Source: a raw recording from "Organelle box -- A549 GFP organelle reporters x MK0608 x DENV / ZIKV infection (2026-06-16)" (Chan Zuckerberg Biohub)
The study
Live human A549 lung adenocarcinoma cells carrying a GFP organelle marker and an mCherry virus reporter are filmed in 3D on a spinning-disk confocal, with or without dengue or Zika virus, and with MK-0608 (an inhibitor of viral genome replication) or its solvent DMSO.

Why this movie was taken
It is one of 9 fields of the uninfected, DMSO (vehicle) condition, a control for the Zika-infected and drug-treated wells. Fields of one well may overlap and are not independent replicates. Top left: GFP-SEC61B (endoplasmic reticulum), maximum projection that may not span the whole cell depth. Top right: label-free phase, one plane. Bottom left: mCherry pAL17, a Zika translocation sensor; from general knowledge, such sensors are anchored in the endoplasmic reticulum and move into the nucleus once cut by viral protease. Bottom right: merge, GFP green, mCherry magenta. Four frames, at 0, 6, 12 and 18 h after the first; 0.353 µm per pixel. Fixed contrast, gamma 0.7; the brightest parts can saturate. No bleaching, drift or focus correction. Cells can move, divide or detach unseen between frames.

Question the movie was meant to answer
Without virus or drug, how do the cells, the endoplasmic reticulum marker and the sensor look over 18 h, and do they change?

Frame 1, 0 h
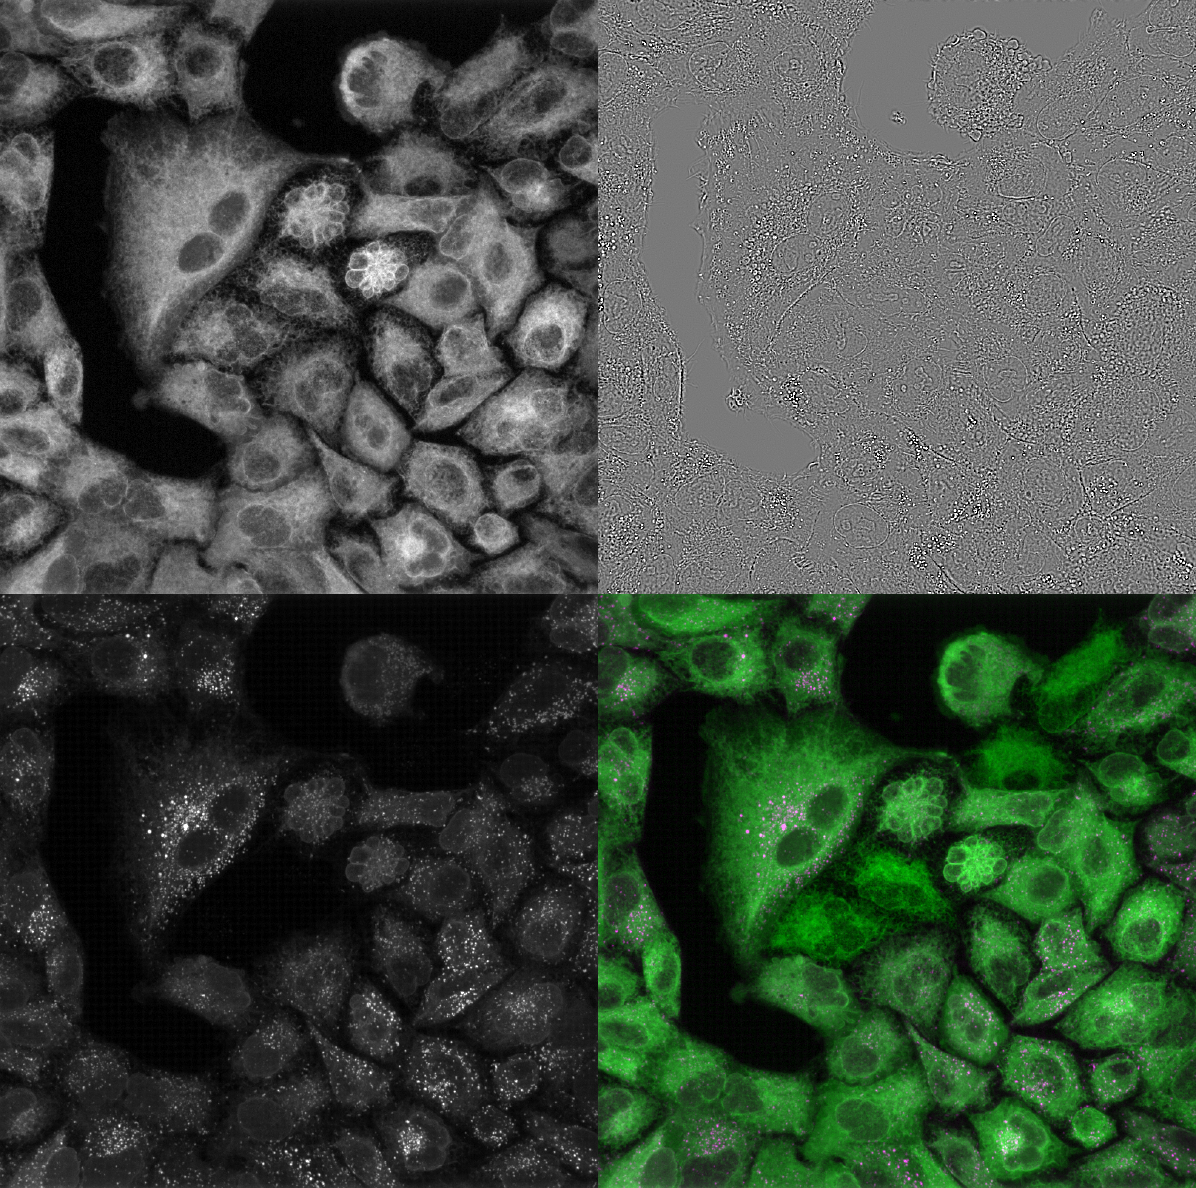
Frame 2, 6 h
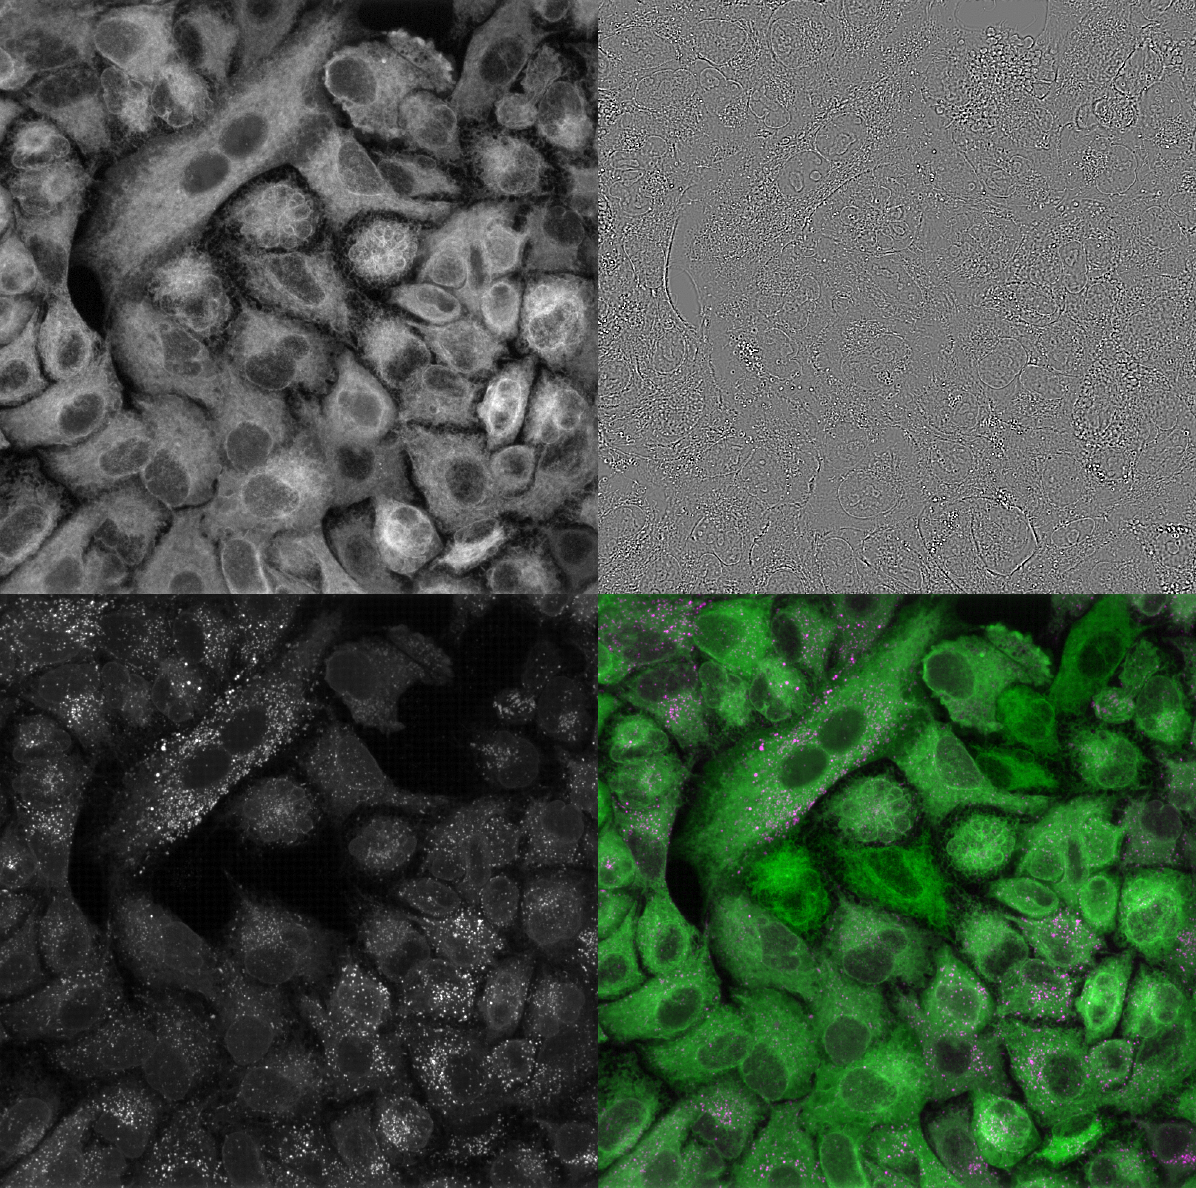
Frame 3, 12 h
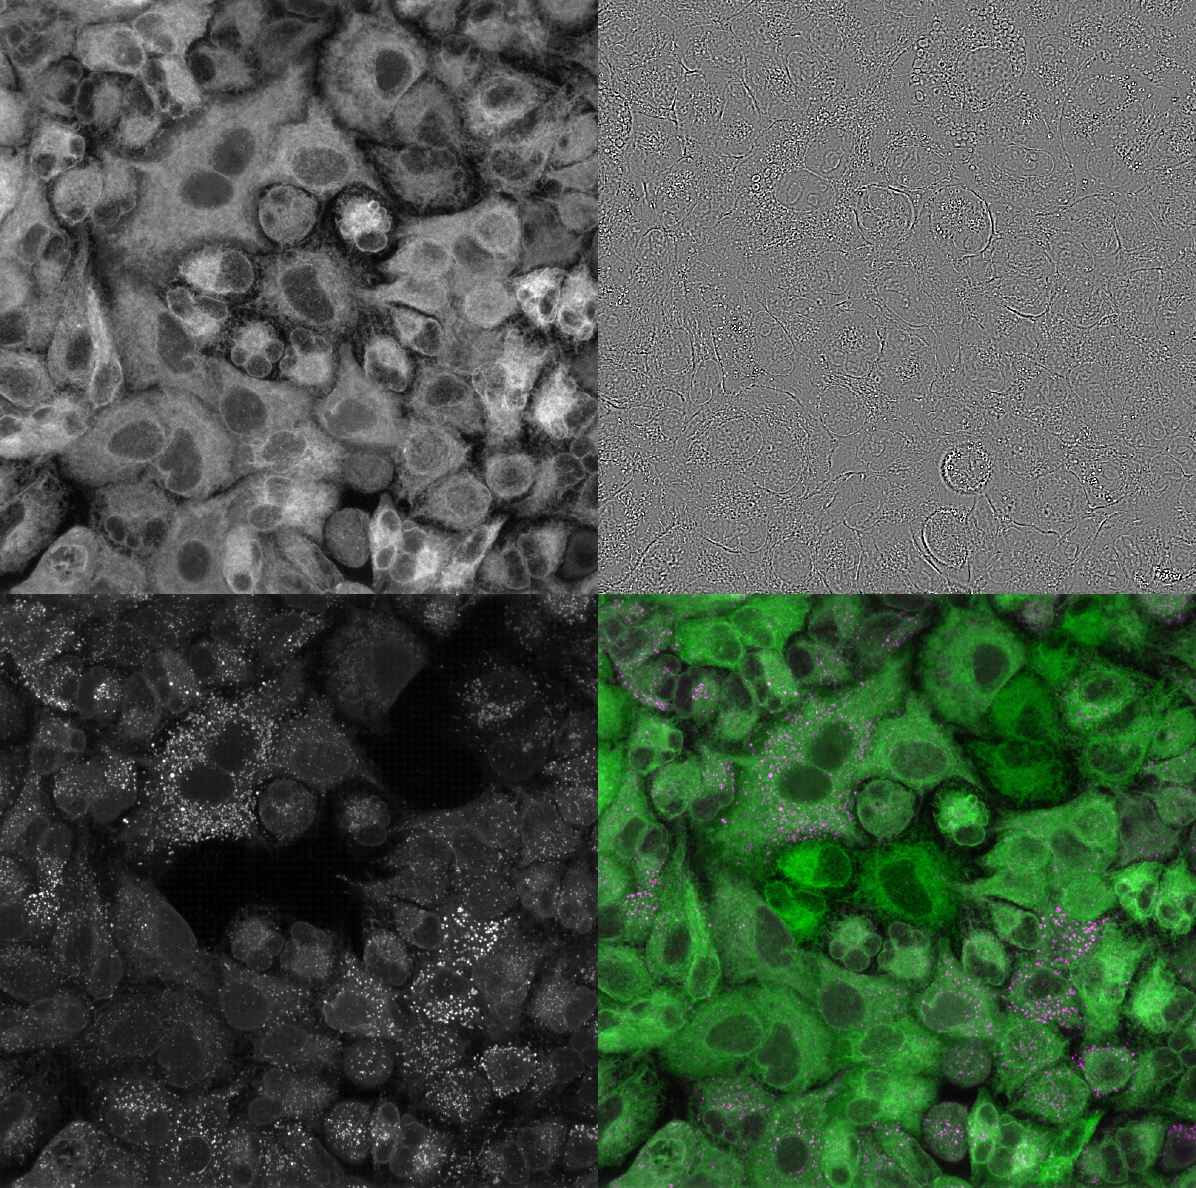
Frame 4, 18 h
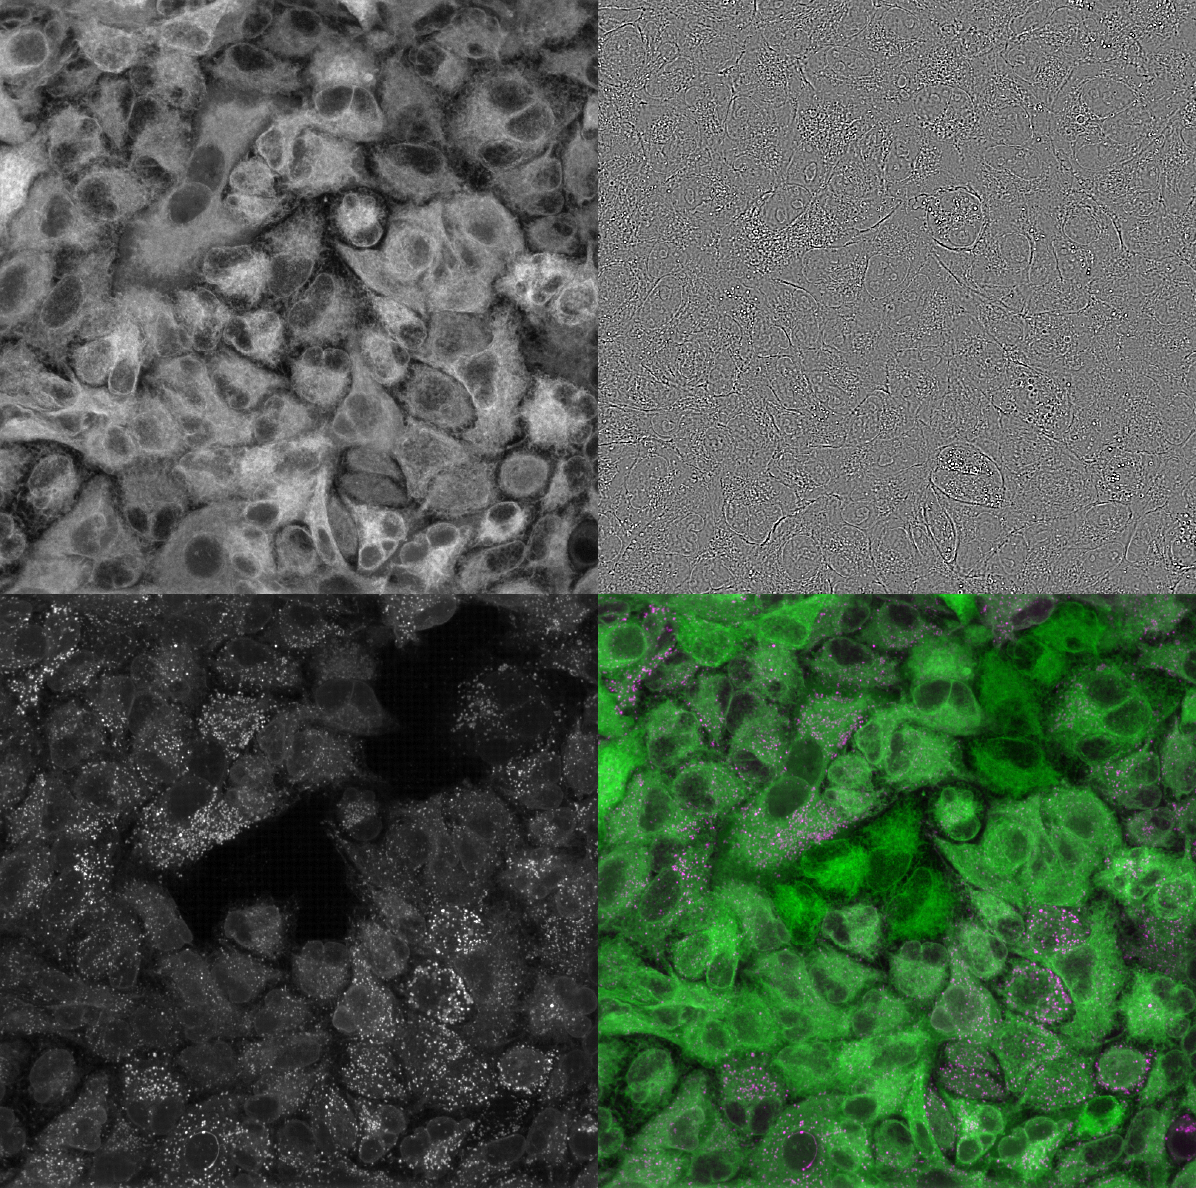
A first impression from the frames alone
Neighbouring petal-nucleus cells: similar at 0 and 6 h, both rounded at 12 h, different at 18 h. Two cells close together carry an unusual rosette of many small SEC61B-rimmed compartments around an ER-rich centre. The rosettes last from 0 to 6 h, so they are not a brief mitotic stage. By 12 h both cells appear rounded and one has lost its clear lobes. At 18 h one is still rounded with a few compartments, and the other is no longer recognisable. The proximity, shared shape and apparent rounding in the same interval suggest sisters from one faulty division, or two cells that left a prolonged mitosis as micronucleated cells. This is inference: no division was filmed and identity across 6 h gaps is uncertain. The useful question is whether such fragmented cells can re-enter mitosis and with what outcome.

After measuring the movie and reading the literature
Neighbouring cells with flower-shaped, fragmented nuclei
Two neighbouring untreated lung cancer cells carried what look like nuclei split into a flower-like ring of small compartments, in both of two pictures six hours apart; both looked round in the next picture, but whether they are sisters, or divided, could not be tested.

The tests that would decide this finding could not be run: there is no DNA or spindle label, no lineage, frames are six hours apart, and the automatic count of rosettes failed. What follows describes one pair of cells.

Nuclei in cancer cell cultures are often lobed or split. In this uninfected, solvent-treated A549 field, 2 of 2 neighbouring cells carry, at both 0 and 6 h, about ten or more compartments round an ER-rich hub. Ten measured compartments were 4-8 µm across with brighter rims in both the ER marker and the sensor; bleed-through does not explain the second channel. Some petals contain nucleolus-like bodies in phase. I infer nuclear lobes or micronuclei in interphase, at about 80%. The rim measure is biased by hand-placed points and by taking maxima, so the main support is what is visible in three channels.

At 12 h both cells look round in phase. In cell 2 rimmed compartments remain, so open mitosis in that frame is unlikely. Cell 1 is undecided: round outlines remain in phase, but its ER is evenly spread. The centre-to-periphery ER ratio does not settle this: cell 1 (1.30) matches cell 2 at 6 h (1.28) and another rounded cell (1.38); only one mitotic-looking reference differed (0.45). Mitosis between frames remains possible for both.

At 18 h cell 2 has about three compartments, the largest 11-13 µm. The data are maximum projections that may not span the cell. Projection cannot readily create matching rims and nucleolus-like bodies, because phase is a single plane, but tilt, rounding and overlap could produce the apparent fall in number and the loss of petals in cell 1. Cell 1 has no certain successor; a small touching pair nearby is brighter than it, which speaks against a simple match but is confounded by overlap.

Full rosettes were seen in 0 of 5 other movies, and milder lobed nuclei in 5 of 5, across conditions. With one strict pair, shared origin is plausible (about 35%) but untested; one milder lobed pair in A_4_7 is only suggestive.

No paper accompanies the record. The nearest paper opened, PMC12863304, shows paclitaxel multimicronuclei arising right after division. PMC7502055 shows that micronucleated HeLa cells can divide repeatedly, so the first reader's general question is largely answered. What is left is one untreated A549 example.

Verdict: the shapes are real and striking, an instance of a known kind; sister origin, cause and re-entry into mitosis cannot be told from these frames.

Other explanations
1. Sisters of one faulty division: about 35%; compatible with the main explanation; untested.
2. Lobes made in interphase by cytoskeletal pulling on a soft envelope: about 25%. For: petals round a hub; lobed nuclei in 5 of 5 other movies. Untested: no tubulin or lamin marker; the published mechanism is for paclitaxel.
3. Cell 1 divided by 18 h into the small touching pair: about 20%. For: evenly spread ER at 12 h, nearby sensor-positive pair. Against: brighter than cell 1 (GFP median 101 and 124 against 71; sensor 29 and 39 against 20), though overlap with the giant cell and smaller size confound this; a large-nucleus neighbour may be the parent.
4. Rounding by stress, detachment or crowding: about 50%. For: cell 2 round at 12 and 18 h as the field fills. Against: no death seen.
5. Petals are vacuoles or swollen ER: about 10-15%. Against: nucleolus-like bodies; no separate nucleus seen.
6. Display or noise artefact: about 2%.

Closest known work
Nearest opened: PMC12863304 (passages). In paclitaxel, live-imaged multimicronuclei always arose right after division, never in interphase, while nuclear deformation also arose in interphase. Same: multi-compartment nuclei. Differs: drug-treated; no rosette pair followed through rounding.
PMC7502055 (passages opened): micronucleated HeLa cells, including untreated micronucleated controls, followed for up to 96 h; they can sustain several divisions, with more mitotic errors. It answers in general whether micronucleated cells divide again. Differs: HeLa, mostly etoposide, no rosettes in the passages read.
PMC4350100 (passages opened): lobulated nuclei from faulty envelope reassembly after YB-1 loss in HeLa.
PMC9066052 (passages opened): GFP-SEC61B imaging of ER round misaligned chromosomes leading to micronuclei; induced, other cell lines.
PMC11786023 (opened): commentary on soft envelopes and taxane micronucleation.
PMC2851613, PMC6721694, PMC6199859: abstracts only.
Left as new: one untreated A549 rosette pair, described, with no mechanism.

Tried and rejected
- Ring detector with clustering (a check gave no output): hundreds of rings per frame in ordinary ER; rosettes not separated. No prevalence or pair claim is made.
- Rim values from misplaced points replaced by; they show that the metric is not specific off target.
- Centre-to-periphery GFP ratio as a test of mitosis: rejected. Cell 2 at 6 h, with clear petals, gives 1.28; cell 1 at 12 h gives 1.30; another rounded cell with no visible plate gives 1.38; the one mitotic-looking reference gives 0.45. It detects a central gap only, and the reference was chosen by eye.
- Matching the 18 h small pair to cell 1 by brightness: inconclusive, and the values do not match.
- A_4_7 lobed pair: several lobes at 0 h, fewer and larger nuclei at 6 h; milder, identity inferred.

